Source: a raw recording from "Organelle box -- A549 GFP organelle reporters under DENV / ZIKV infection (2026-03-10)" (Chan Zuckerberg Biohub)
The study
Live human A549 lung adenocarcinoma cells, each well carrying one GFP-tagged organelle marker, were imaged in 3D every 6 h on a spinning-disk confocal under Dengue virus, Zika virus or no infection (two uninfected wells).

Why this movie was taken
It is one of 16 fields filmed with this marker in the Dengue well, C4; the collection allows comparison with Zika (D4) and uninfected (A4, B4) fields shown with the same layout and contrast. It was not chosen for what it shows. Left: GFP-tagged SLC3A2, a plasma membrane marker, as a maximum projection that may not span the full cell depth (gamma 0.7; the brightest parts can saturate). Right: label-free phase of the same field, one plane, reconstructed from brightfield. Scale 0.353 µm per pixel. Only 4 frames, at 0, 6, 12 and 18 h after the first; filming began a few hours after virus was added, exact delay and dose not given. No channel reports which cells are infected. Cells may move, divide or detach unseen between frames. Bleaching, drift and focus are uncorrected.

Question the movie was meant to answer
Do the SLC3A2-GFP signal, cell shape or cell number change over 18 h in a Dengue-exposed well, and does any change differ from that in uninfected or Zika-exposed wells?

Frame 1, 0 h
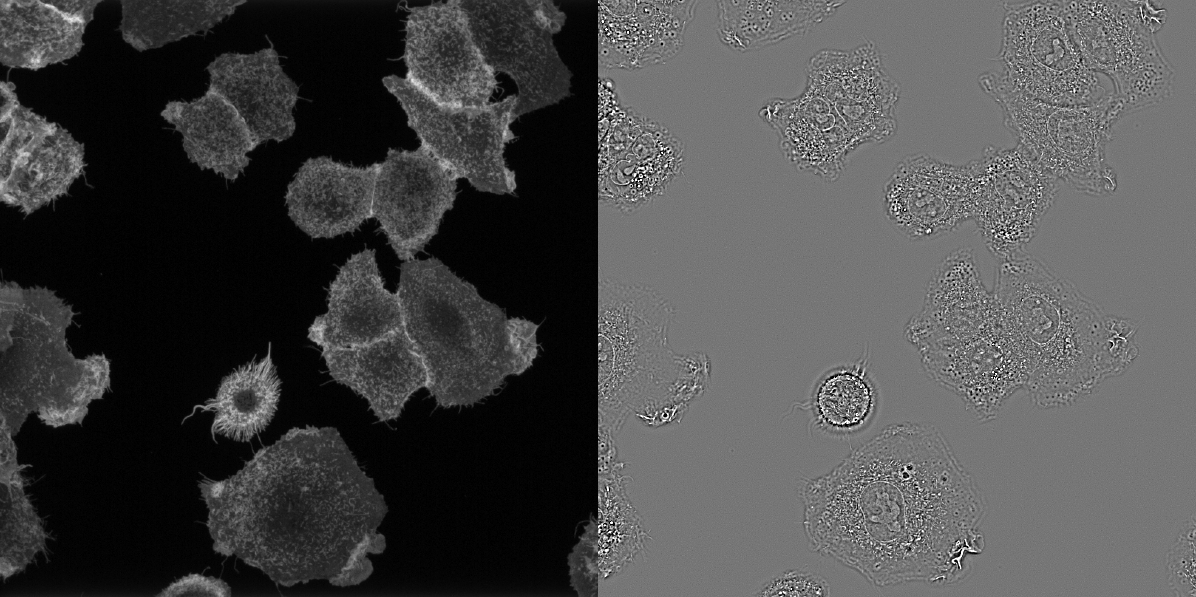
SLC3A2 (CD98 heavy chain) is a single-pass membrane glycoprotein that pairs with light chains such as LAT1 to bring amino acid exchangers to the surface, and it also binds β-integrin tails, linking nutrient uptake to adhesion. Its GFP tag therefore outlines the plasma membrane of these A549 cells. Dengue virus enters by endocytosis and replicates on ER membranes, so any effect on this marker would probably be indirect, through altered synthesis, trafficking, adhesion or survival.

A few hours after exposure, most cells are well spread, in small epithelial islands or alone. SLC3A2 is brighter along shared borders, where two membranes lie side by side, and in folded ruffles at some free edges, which suggests active protrusion. Short bright dashes across the upper surfaces are probably microvilli, and fine filopodia or retraction fibres fringe the margins. Phase shows intact nuclei with nucleoli and granular cytoplasm.

One isolated cell has rounded up, with membrane fibres radiating from it. It could be entering mitosis, detaching, dying or still attaching; its dark centre may only mean that its top lies above the projected slices. Nothing here identifies infected cells, so this is a baseline, not evidence of a viral effect.

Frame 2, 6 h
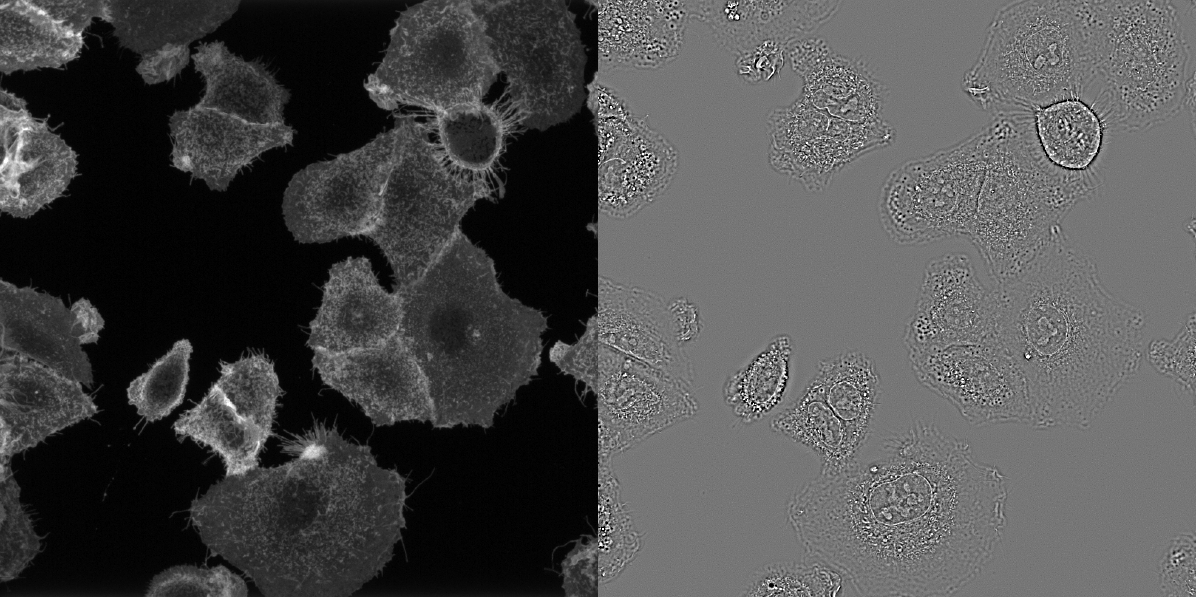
These A549 cells are still cycling and remodelling their adhesions, with no obvious viral damage. Near where the isolated rounded cell sat, two small cells now share a bright SLC3A2 border, each with an intact nucleus. They are probably its respread daughters, which favours mitosis over death in the earlier list, although the division fell between frames. A compact, elongated cell beside them has no clear origin; it may have migrated in or settled from the medium.

In the upper island, a previously spread cell has rounded up, leaving radiating retraction fibres anchored around it. Its smooth outline and lack of blebs suggest mitotic entry, but early detachment remains possible.

Elsewhere, the large cell beside the central pair has lost its ruffled edge, flattened and met the island above. Its membrane looks dimmer, perhaps because fewer folds overlap in projection rather than because SLC3A2 was lost. None of this is specific to Dengue without the uninfected wells.

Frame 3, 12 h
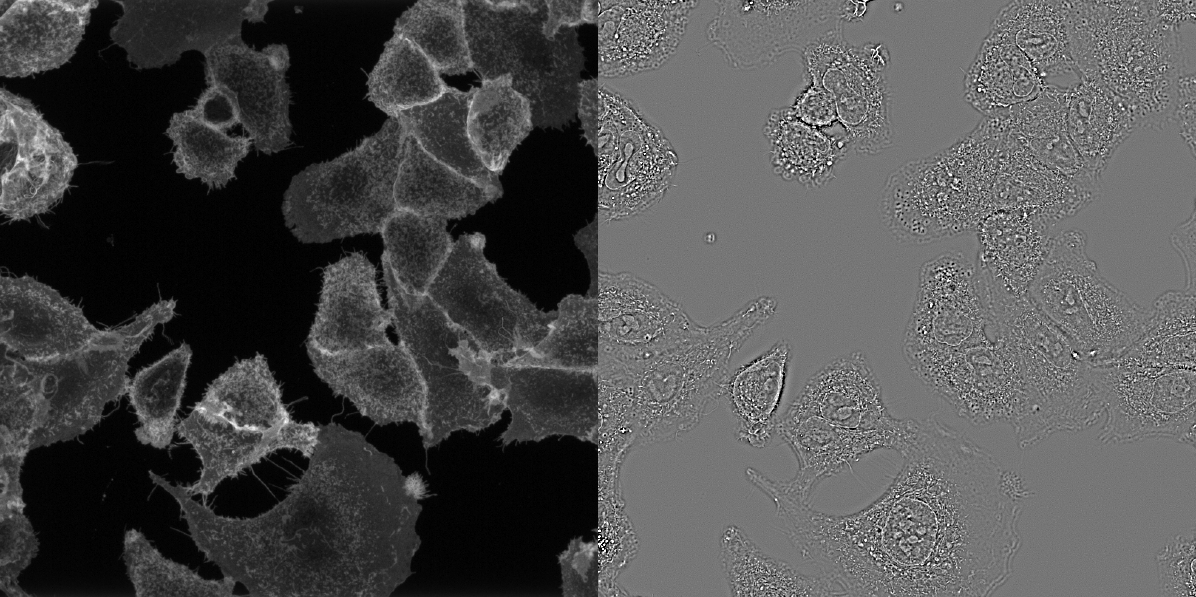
The population is still dividing and rearranging its contacts. Where the rounded cell sat in the upper island, a flat and a more compact cell with intact nuclei now meet along an SLC3A2-lined border, which favours completed mitosis over detachment. Beside them, two compact cells with one nucleus each stand where one larger cell stood, and narrower cells occupy the footprint of the flat cell beside the central pair. Division probably explains some of these, but others may have migrated in from the field edge, so lineages are uncertain.

The probable daughter pair has spread further and kept its bright, folded border. Below it, the large cell has lost its ruffled tuft and drawn its edge into a smooth concave arc between remaining attachments, as actomyosin tension can do. Thin membrane strands span the gap, probably retraction fibres left as the two cells separated, though bridging filopodia are possible.

The isolated two-cell island now holds a third, small rounded cell, its granular body ringed by SLC3A2; the real gap is a smaller opening beside it. It may be a new daughter or a cell losing adhesion. Its lower neighbour has replaced a spiky free edge with rounded blebs, probably membrane lifting off the cortex under pressure. Blebs accompany spreading, cytokinesis and apoptosis alike (PMC6391022), so they do not reveal infection. SLC3A2 stays mainly at the surface.

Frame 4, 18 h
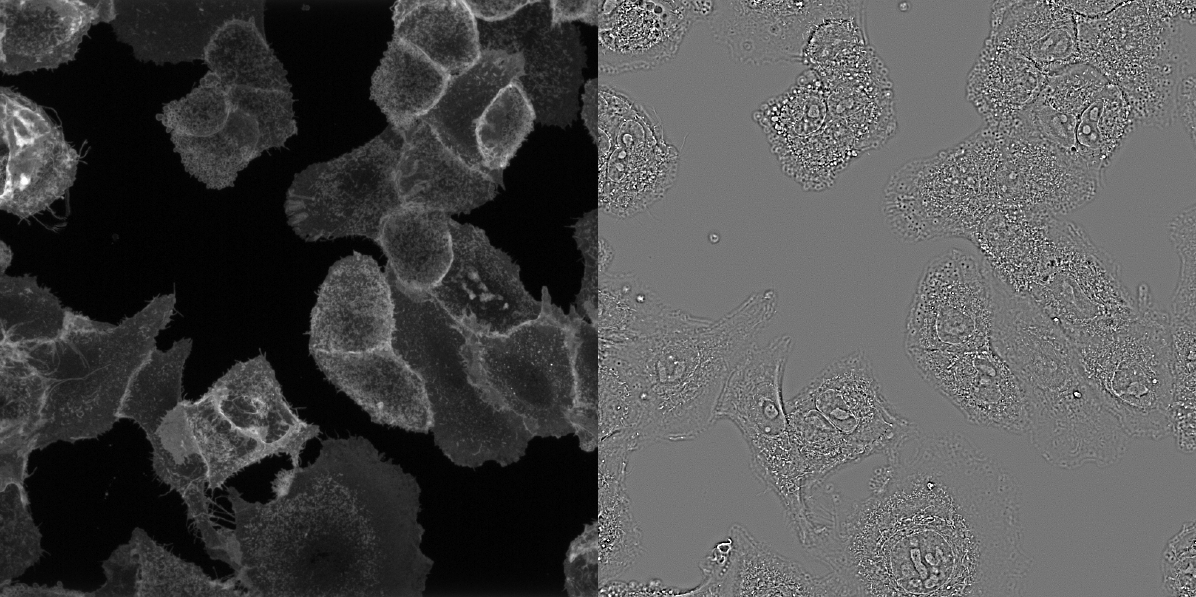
The cells are spreading and knitting their islands together rather than detaching. The compact elongated cell beside the central pair has flattened and now touches both that pair and the island next to it. It is therefore viable, and its dimmer SLC3A2 probably reflects a thinner, less folded surface. In the once two-cell island, a compact cell with a clear nucleus lies where the small rounded cell was, probably that cell respread. A new SLC3A2 border crosses the former large upper cell, making four outlined cells and suggesting another division. Rounded blebs now fringe several of them.

In the large island, two neighbouring cells have closed the slit beside the long flat cell, which has pushed a broad lamella into open space. Its border with the next cell is now a serrated band, probably overlapping lamellae. Nearby, one cell has SLC3A2 patches over its middle, either dorsal membrane folds or internal membrane. The large lower cell has withdrawn its long arm, ending the arc.

There is no widespread rounding or relocation of the marker. Yet mean SLC3A2 signal over cell-covered area is about 14% lower than at 12 h, and the field's total is about 9% lower although cells cover slightly more of it. Spreading alone would not lower the total; bleaching, focus, cells leaving the field or less surface protein could.

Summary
SLC3A2 carries amino acid exchangers to the plasma membrane and ties them to β-integrins, so its GFP tag traces the surface through which A549 cells feed, adhere and move. At 0 h most cells are spread, with signal strongest at shared borders and ruffles. An isolated rounded cell is replaced by 6 h by two small adjoining cells, probably its daughters. Another cell rounds up at 6 h on radiating retraction fibres, and by 12 h spread cells occupy its place, again favouring mitosis. Both divisions fall between frames. By 12 h narrower cells fill the former area of one large flat cell, through division, immigration or both. An isolated two-cell island gains a small rounded cell at 12 h and holds four cells at 18 h, with rounded blebs on some free edges. Protrusion and retraction continue throughout: ruffled edges flatten, strands span a newly opened gap at 12 h, and by 18 h cells broaden lamellae and close gaps within islands. SLC3A2 remains mainly at the surface, and its local brightness follows folding and overlap as well as any change in amount.

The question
The movie answers this partly. Cell shape clearly changes, more cells are visible at 12 and 18 h than at 0 h, and cells cover about 40% of the field at first and 60% at the end. Cells crossing the field edge make net growth uncertain. There is no widespread rounding, detachment or relocation of SLC3A2. Rounding, blebbed edges, overlapping lamellae and bright central patches also occur in uninfected fields, so none is specific to Dengue.

The signal does differ. Over 18 h, mean SLC3A2 signal per covered area fell about 17% here, 16% in a second Dengue field and 11% in one Zika field, against changes of −8 to +8% in three uninfected fields from two wells. Total signal rose 27%, 8% and 6% in the virus-exposed fields but 58 to 73% in the uninfected ones, and from 12 to 18 h it fell in all three exposed fields while rising in all three uninfected. This fits slower growth or less surface marker after exposure, but it is only suggestive: each virus has one well, two exposed fields began denser than the controls, infected cells are unmarked, and bleaching and focus are uncorrected. Effects after 18 h would be missed.

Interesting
1. The large lower cell keeps one very large nucleus with several nucleoli and does not visibly divide over 18 h while other cells probably do. It may be polyploid or senescent; I am moderately confident that it is unusual, but not of the cause. DNA content, EdU and p21 staining would test this.

2. One cell in the large island has SLC3A2 patches over its middle at 18 h. These could be dorsal ruffles, macropinosomes or another internal pool. Similar patches are present in uninfected cells from the first frame, so infection is not needed. Confidence in their identity is low from a projection and one frame. Individual z-slices, fluid dextran uptake and endosome markers would separate them.

3. Compact cells with complete SLC3A2 outlines sit against or over flatter neighbours in the upper island at 12 and 18 h, and a curved membrane profile lies within the probable daughter pair at 18 h. This could be simple overlap or, less likely, one cell entering another. Confidence is low; z-stacks, faster imaging and E-cadherin labelling with ROCK inhibition would help.

4. The isolated island swaps spiky edges for rounded blebs between 6 and 12 h, and they persist on several cells at 18 h. This could follow division, loosened cortex attachment or early stress. Confidence that they are blebs is fairly high, but low for the cause. Minute-scale imaging with an actin marker and annexin V would tell these apart.

